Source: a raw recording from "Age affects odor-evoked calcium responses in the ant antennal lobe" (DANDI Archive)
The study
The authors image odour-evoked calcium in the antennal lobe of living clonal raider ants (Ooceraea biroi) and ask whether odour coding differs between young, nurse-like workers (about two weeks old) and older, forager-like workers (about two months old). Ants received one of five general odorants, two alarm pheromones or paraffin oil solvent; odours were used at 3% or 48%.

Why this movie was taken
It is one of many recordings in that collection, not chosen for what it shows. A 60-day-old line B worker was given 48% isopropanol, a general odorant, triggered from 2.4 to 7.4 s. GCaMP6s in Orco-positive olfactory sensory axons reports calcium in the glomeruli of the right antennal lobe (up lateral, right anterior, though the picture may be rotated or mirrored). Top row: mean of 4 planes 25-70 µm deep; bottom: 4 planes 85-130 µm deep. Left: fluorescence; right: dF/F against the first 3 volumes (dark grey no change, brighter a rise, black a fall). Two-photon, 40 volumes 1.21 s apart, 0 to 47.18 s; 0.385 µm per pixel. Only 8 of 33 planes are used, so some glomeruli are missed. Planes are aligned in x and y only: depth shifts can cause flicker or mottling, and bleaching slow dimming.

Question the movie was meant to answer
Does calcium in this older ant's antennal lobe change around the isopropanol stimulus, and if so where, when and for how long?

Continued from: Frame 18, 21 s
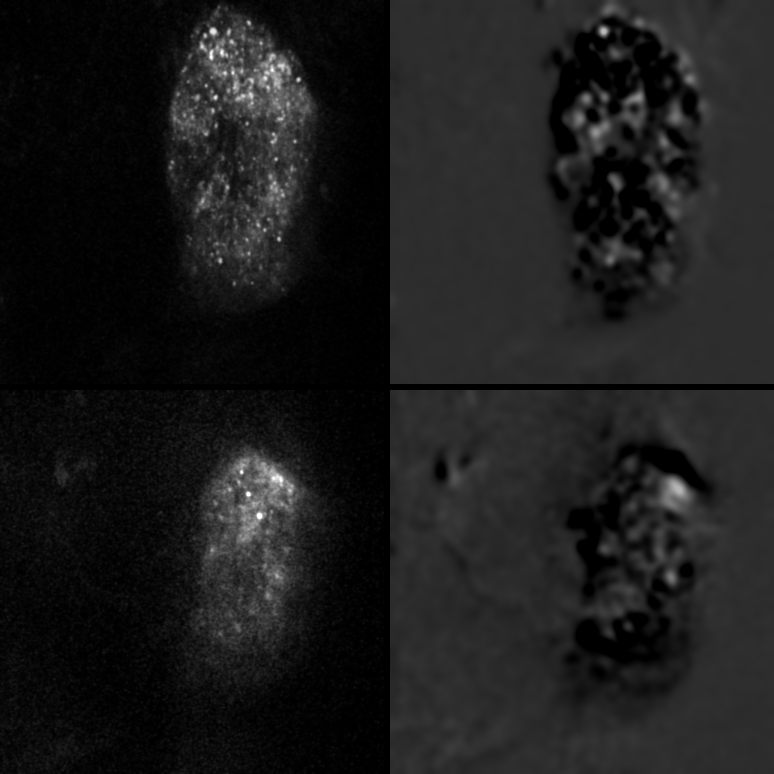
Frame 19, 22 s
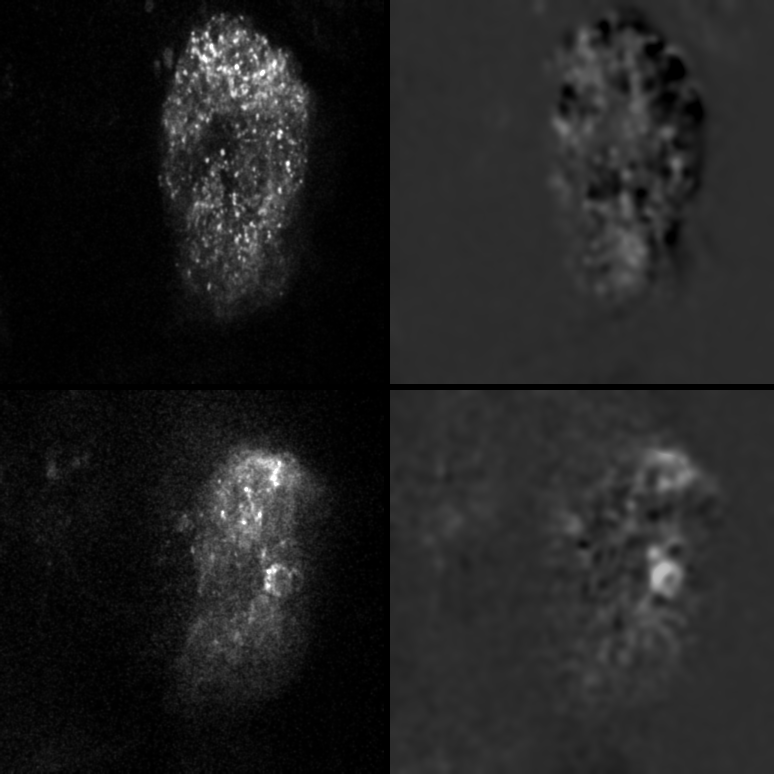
The brain springs back close to its baseline position, and both deep glomeruli still carry calcium in their sensory terminals about 14.4 s after isopropanol should have stopped. The ring glomerulus is sharp again, so its loss one volume ago was displacement, not clearance. Its rise follows the rim around a dimmer centre, strongest on the inner side, and it is about half again as bright as at 1 s, when the lobe lay nearly in the same place. The large deep falls have vanished and the surrounding deep neuropil is nearly flat, so this rise stands out clearly from movement. What sustains the calcium remains open.

Beneath the arc, the compact two-banded rise becomes a weaker-looking loop around a dimmer centre, which fits one rimmed glomerulus. Its fluorescence is nearly unchanged across the lurch and remains more than a third above its 1 s level, so lingering calcium explains it better than shifted edge tissue alone, though its outer side merges with the returned arc. The shallow axons show milder mottling, with falls mainly along one flank and no convincing response.

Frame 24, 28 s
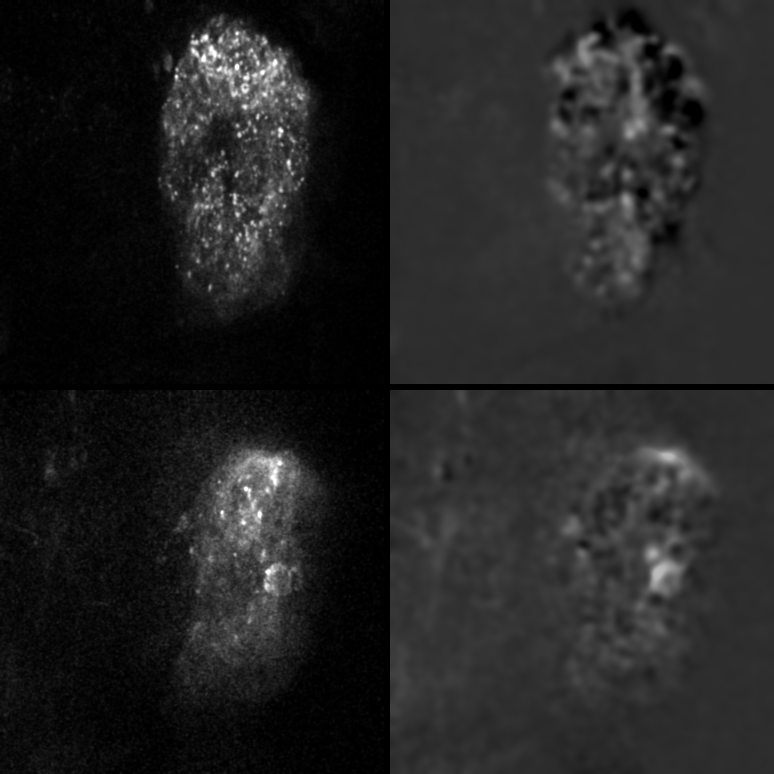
The ring glomerulus still carries a raised signal about 20 s after isopropanol should have stopped, while the glomerulus beneath the arc has lost roughly three quarters of its rise. Beneath the arc, the loop holds until about 24 s, then fades over the next few volumes to a faint trace as the arc itself sharpens. That is what calcium clearing from its terminals would look like, though the arc's change means the lobe's edge is still shifting slightly.

The brain is calmer now, and the ring's rise only softens a little and looks more filled. The small, fixed bright and dark spots beside it suggest a lasting displacement from baseline, so a better-placed rim could supply part of the signal. Calcium is still the better explanation for most of it: in a second isopropanol recording from this ant, the same glomerulus stays raised for a similar time while the lobe is still. Continued firing or slow clearance could hold it up.

The fibres beside the lobe brighten a second time from about 24 s, with no new odour and no lurch. Their pattern resembles that seen during the stimulus, so they are probably active again, spontaneously or with some movement of the ant. The diffuse deep rise swells around 24 to 25 s and subsides, without behaving like a glomerular response. The shallow axons keep their flank of falls and show no new response.

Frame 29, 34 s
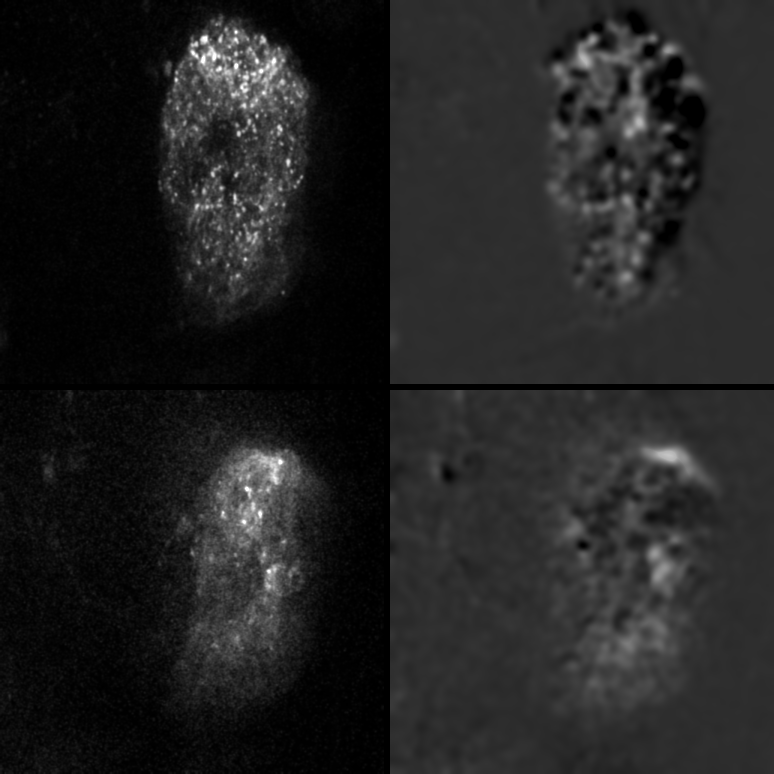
The ring glomerulus is losing its raised signal about 20 to 26 s after isopropanol should have stopped, but its sensory terminals may be clearing calcium and drifting out of the imaged planes at once. Its rise stays strong around a dimmer centre at 29 s, then weakens over the next few volumes to a patchy remnant. A gradual decline fits pumps removing calcium after firing slows. However, its labelled rim also breaks up, leaving mainly a bright inner side, and falls open along its outer side at 33 s, so the decay cannot be timed cleanly. The small rounding at 34 s is within this flicker. Beneath the arc, only a faint, flickering loop remains among falls from about 31 s, consistent with near-complete recovery there.

The fibres beside the lobe reach the peak of their second brightening at about 29 s and fade back toward baseline by 34 s. No glomerulus rises with them, so this activity is not another odour response. Slow displacement is the likelier cause of the remaining changes: the diffuse rise at the opposite end returns from about 30 s while the arc stays bright, and shallow falls deepen along the same flank.

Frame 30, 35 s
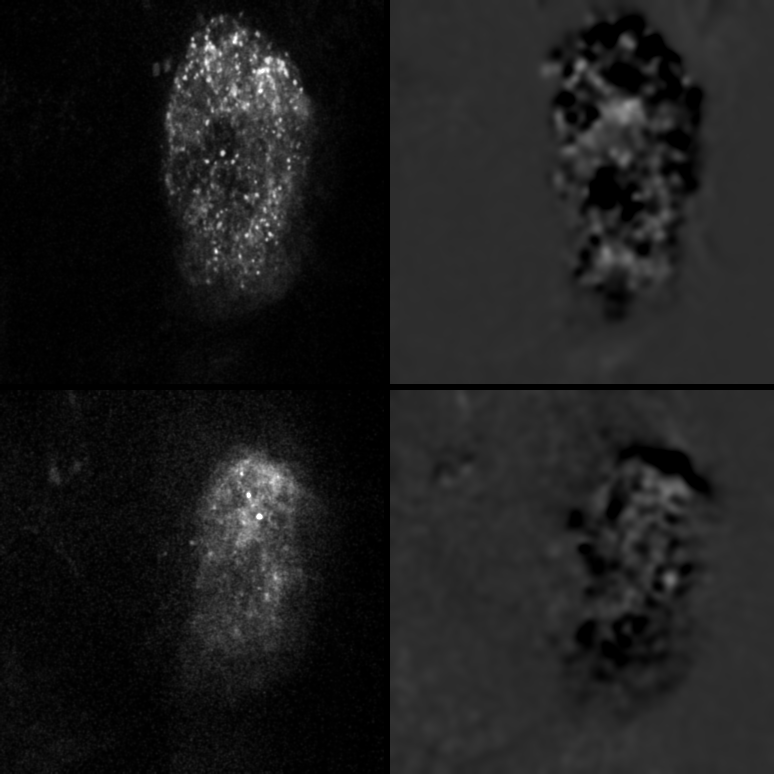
The brain lurches again, so this volume says little about calcium in the sensory axons about 28 s after isopropanol should have stopped. The deep planes look much as they did at 21 s. Within one volume the arc flips to a strong fall, the diffuse rise at the opposite end becomes a cluster of falls, and labelled tissue outside the lobe shifts. The ring glomerulus shrinks to one small bright spot and its labelled rim is lost, probably because its terminals have left the imaged planes.

The shallow axon puncta are exchanged too, but into a different arrangement from that at 21 s: a dim region below the core opens into a deep fall, while a smooth rise appears beside the core. Their arrival together favours displacement over new firing. Beneath the arc there is now only a weak, patchy rise, not the compact bands of 21 s. Because the deep planes are in a fairly similar position, some of that earlier brightness was probably lingering calcium that has since cleared, rather than only shifted edge tissue.

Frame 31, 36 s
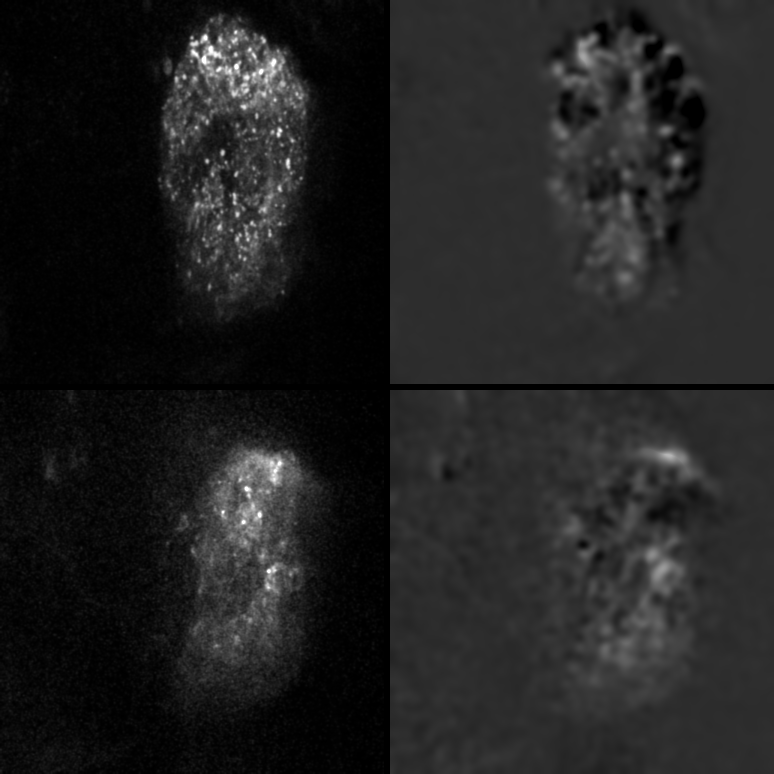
The brain springs back from its lurch, and the ring glomerulus returns with a modest rise about 29 s after isopropanol should have stopped. Its disappearance at 35 s was therefore displacement, not sudden calcium clearance. The labelled rim is partly visible again, brightest on its inner side, and the rise forms a small, uneven loop there. Some calcium may still linger in these terminals, but its return alone does not settle this: the arc and the diffuse rise at the opposite end came back in the same volume, so the lobe is still not at its baseline position and a better-placed rim could supply part of the signal.

Beneath the arc, the sensory terminals now show mostly falls and no loop, as expected if their calcium has cleared, though displacement could deepen those falls. The shallow axons lose the deep fall below the core and the smooth rise beside it weakens, confirming both as largely movement. A patchy rise at their dimmer end arrives with this rebound, so it is not convincing firing.

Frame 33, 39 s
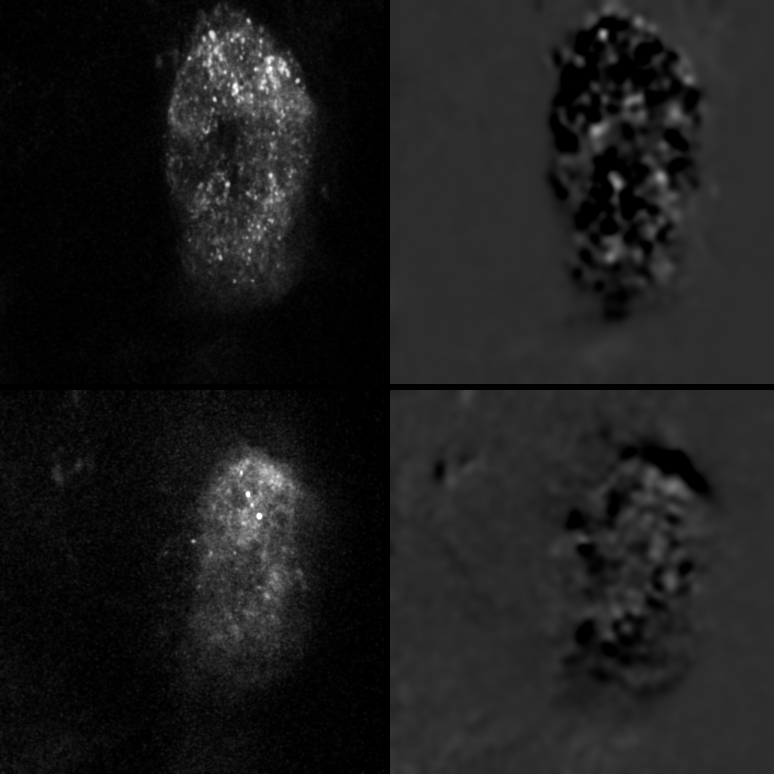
The brain lurches for the third time, again hiding the sensory axons' state about 31 s after isopropanol should have stopped. One volume earlier, the ring glomerulus showed a slightly fuller loop around a dimmer centre, but the arc and the diffuse rise at the opposite end strengthened with it, so position could explain that gain as easily as calcium. Now the arc flips to a deep fall, falls replace the diffuse rise, and the ring's labelled rim and most of its rise vanish together.

The deep planes move much as in the two earlier lurches, while the shallow planes come closer to their position at 21 s than to that at 35 s, so the lurches share a direction at depth but differ in extent or timing. They come at uneven intervals, so occasional muscle contractions are a likelier guess than a steady pulse. In the shallow lobe, falls spread almost everywhere as puncta are exchanged within one volume, favouring displacement over widespread inhibition. Just inside the arc, only a weak, patchy band appears, as at 35 s. At 21 s, with the lobe in a similar position, that glomerulus was about a quarter brighter than now, which supports lingering calcium in its terminals then.

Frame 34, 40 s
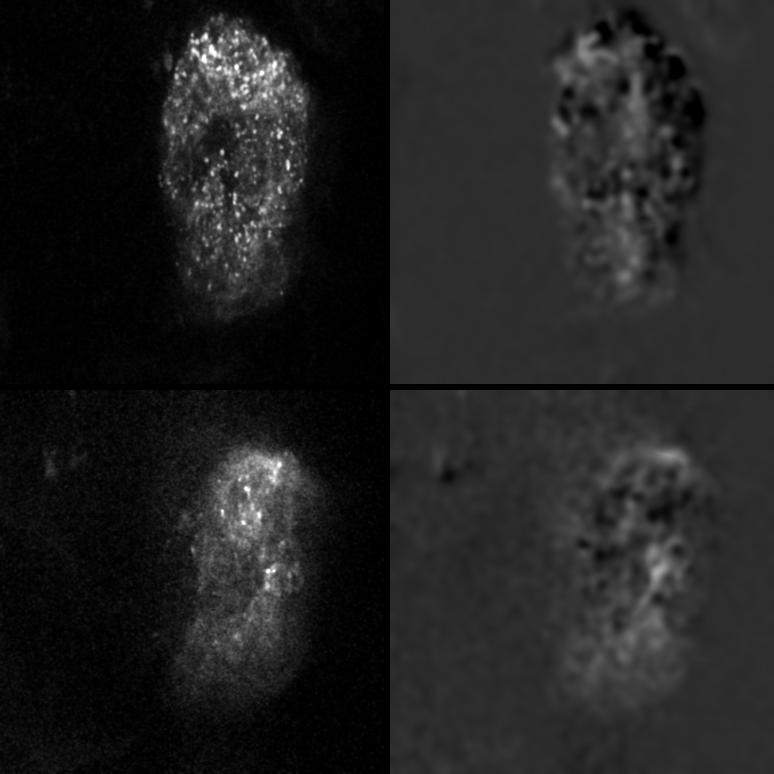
The brain rebounds from its third lurch, and the ring glomerulus comes partly back into the imaged planes about 33 s after isopropanol should have stopped. Its labelled inner side is bright again, but the raised signal is no longer a loop. It is concentrated on that inner side and continues as a thin streak beyond the glomerulus. Calcium filling one glomerulus's terminals should stay within its rounded border, so the streak is more likely a bundle of sensory axons or a border between glomeruli brought into the planes. Residual calcium on the inner side remains possible, but the evidence for it is now weak.

A shorter arc and the diffuse rise at the opposite end return in the same volume, as after earlier lurches. Beneath the arc, the terminals show mainly falls, consistent with recovery. The shallow lobe's widespread falls also reverse within one volume, confirming displacement rather than inhibition; the falls that remain lie mainly along one flank, and the elongated rises beside the core and toward the dimmer end arrive with the rebound.

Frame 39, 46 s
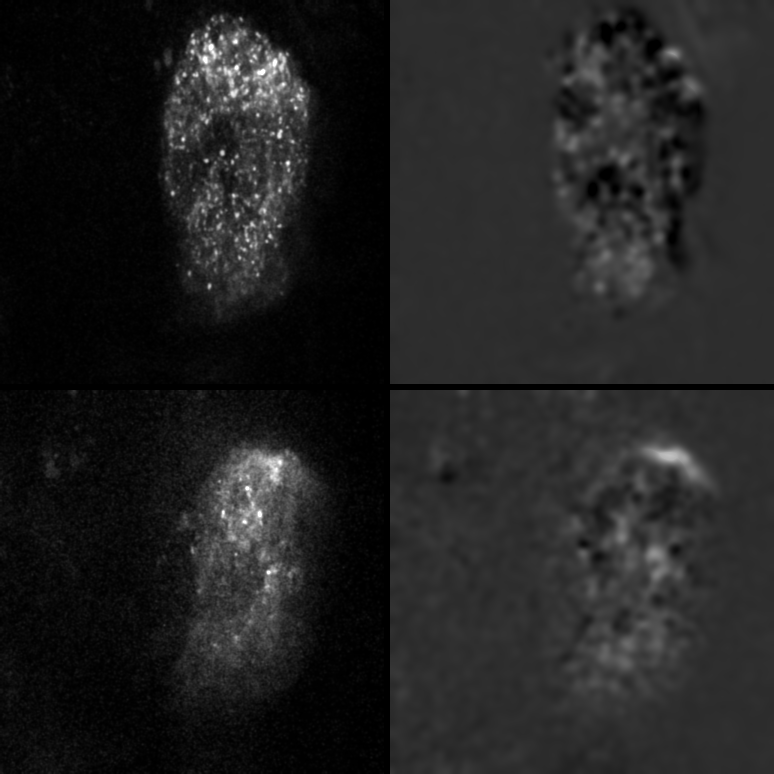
The sensory axons show no new odour response 33 to 39 s after isopropanol should have stopped, and the ring glomerulus keeps only a doubtful remnant. From 40 to 45 s the brain is fairly calm: the shallow puncta and their rises and falls hold nearly fixed, so they look like a lasting offset from baseline rather than firing. Over those volumes the deep streak breaks up as the arc lengthens, which fits a bundle or border slipping out of the imaged planes. The ring's rise shrinks to a patch on its inner side.

At 46 s the shallow lobe jumps again, this time back almost to where it lay at 1 s, before the odour. Shallow puncta are exchanged in one volume, the elongated rise beside the core is lost, and falls open below the core. The deep planes move little, and the arc stays strong instead of flipping to a fall. Compared with 1 s, the flank glomerulus and the one beneath the arc are back at their resting fluorescence, and the ring is within about a tenth of it. Their terminals have therefore cleared nearly all the odour-evoked calcium.

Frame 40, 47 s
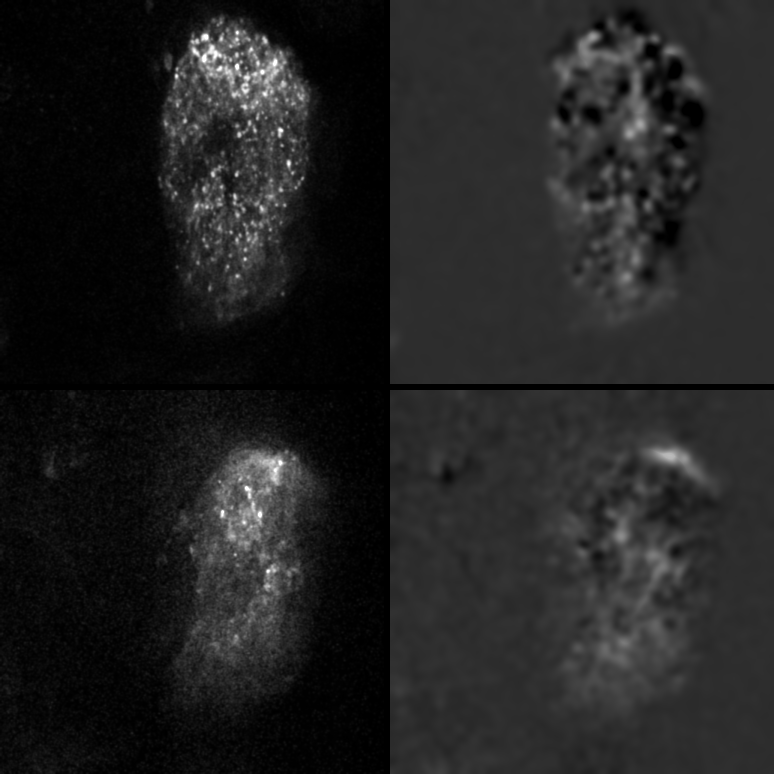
The shallow lobe moves back from its last jump, and the recording ends with no glomerulus showing clear odour-driven calcium, about 40 s after isopropanol should have stopped. In the shallow lobe, the elongated rise beside the core returns and the falls below it break up within one volume, so both depend on position. At the deep ring glomerulus, the compact inner patch loosens as the thin streak reappears beyond its border, which fits a returning axon bundle or border better than calcium. Beneath the arc, falls still suggest recovery.

Taken together, isopropanol activated sensory terminals at a few sites in this older ant, clearly by about 5 s after the trigger. The shallow flank site faded first, the one beneath the arc by roughly 24 s after offset, and the ring later still, at a time movement hides. Receptor differences or lingering odour could explain that spread. A second isopropanol recording from this ant shows rises at the same three places, whereas ethanol raises the flank region without a matching response at either deep site. The puff alone therefore probably does not account for the deep responses, but the flank response is not specific to isopropanol. Without solvent alone, and with one ant, odour specificity and any effect of age stay open.

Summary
In insects generally, odorant receptors on the antenna turn odour into spikes, and sensory axons sharing a receptor converge on one glomerulus, where calcium entry drives transmitter release. GCaMP6s here reports that sensory input only. Before the trigger at 2.4 s, the axons showed no convincing response above movement. By about 6 s three compact sites began to brighten, and by 7 s all were strong: one on the shallow flank and two deep, one at a ring-shaped glomerulus and one inside the lobe's edge. A smaller rise grew between the deep pair by 8 to 10 s. All outlasted the stimulus, then recovered unequally. The flank site was weak by 13 s and the edge site fell to half its rise by about 16 s and recovered by about 31 s. The ring stayed raised to about 29 s, weakened by 34 s and was near its resting level by 46 s. Receptor firing probably slowed while pumps cleared calcium. The brain moved repeatedly, with deep lurches at 21, 35 and 39 s that temporarily hid the terminals.

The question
Largely answered for this ant. Calcium rises in sensory terminals at a few sites after isopropanol, clear about 3.6 s after the trigger; the 7 s frame shows the three main ones. Recovery takes from several seconds to more than 20 s. Pairs of frames with the brain in nearly the same position separate calcium from movement: the ring and edge sites are brighter at 18 s than at 4 s, and brighter at 19 s than at 47 s, while at 46 s they are close to their level at 1 s. A second isopropanol recording from the same ant shows rises at the same three places, and ethanol raises the flank region without a matching response at the deep pair. That favours an odour response at the deep sites over a response to the puff alone, and makes the flank site less selective. Exact onset and the ring's end remain uncertain. Unimaged planes, a displaced baseline and no solvent recording limit claims about number, odour specificity or age.

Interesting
1. Glomeruli recover at different rates. Their receptors may differ in sensitivity or shut-off, or terminals may clear calcium differently. The slow deep decay also appears in the second isopropanol recording, so I am fairly confident of it, less of the cause. Repeated 3% and 48% trials with solvent, measured odour at the antenna, and antennal recordings would separate these.

2. Labelled fibres beside the lobe brighten from about 5 s, slightly before the glomeruli, fade by about 13 s, and brighten again from 24 to 33 s with no new odour. The same tissue brightens early in the other isopropanol and ethanol recordings of this ant, when the lobe is still. A calcium signal is likelier than displacement, perhaps linked to arousal or movement; what these fibres are is unknown. Tracing them in a high-resolution stack, and filming the ant during solvent puffs, would test this.

3. The brain lurches suddenly and irregularly, with the deep planes moving alike at 21, 35 and 39 s, while some jumps catch only the shallow or only the deep planes, as brief movements would when planes are scanned in turn. Muscle contraction is a plausible cause. Confidence is high for movement but low for its cause. Simultaneous video of gut, mouthparts and antennae, with a calcium-independent fluorophore, would test this across odour and solvent trials.

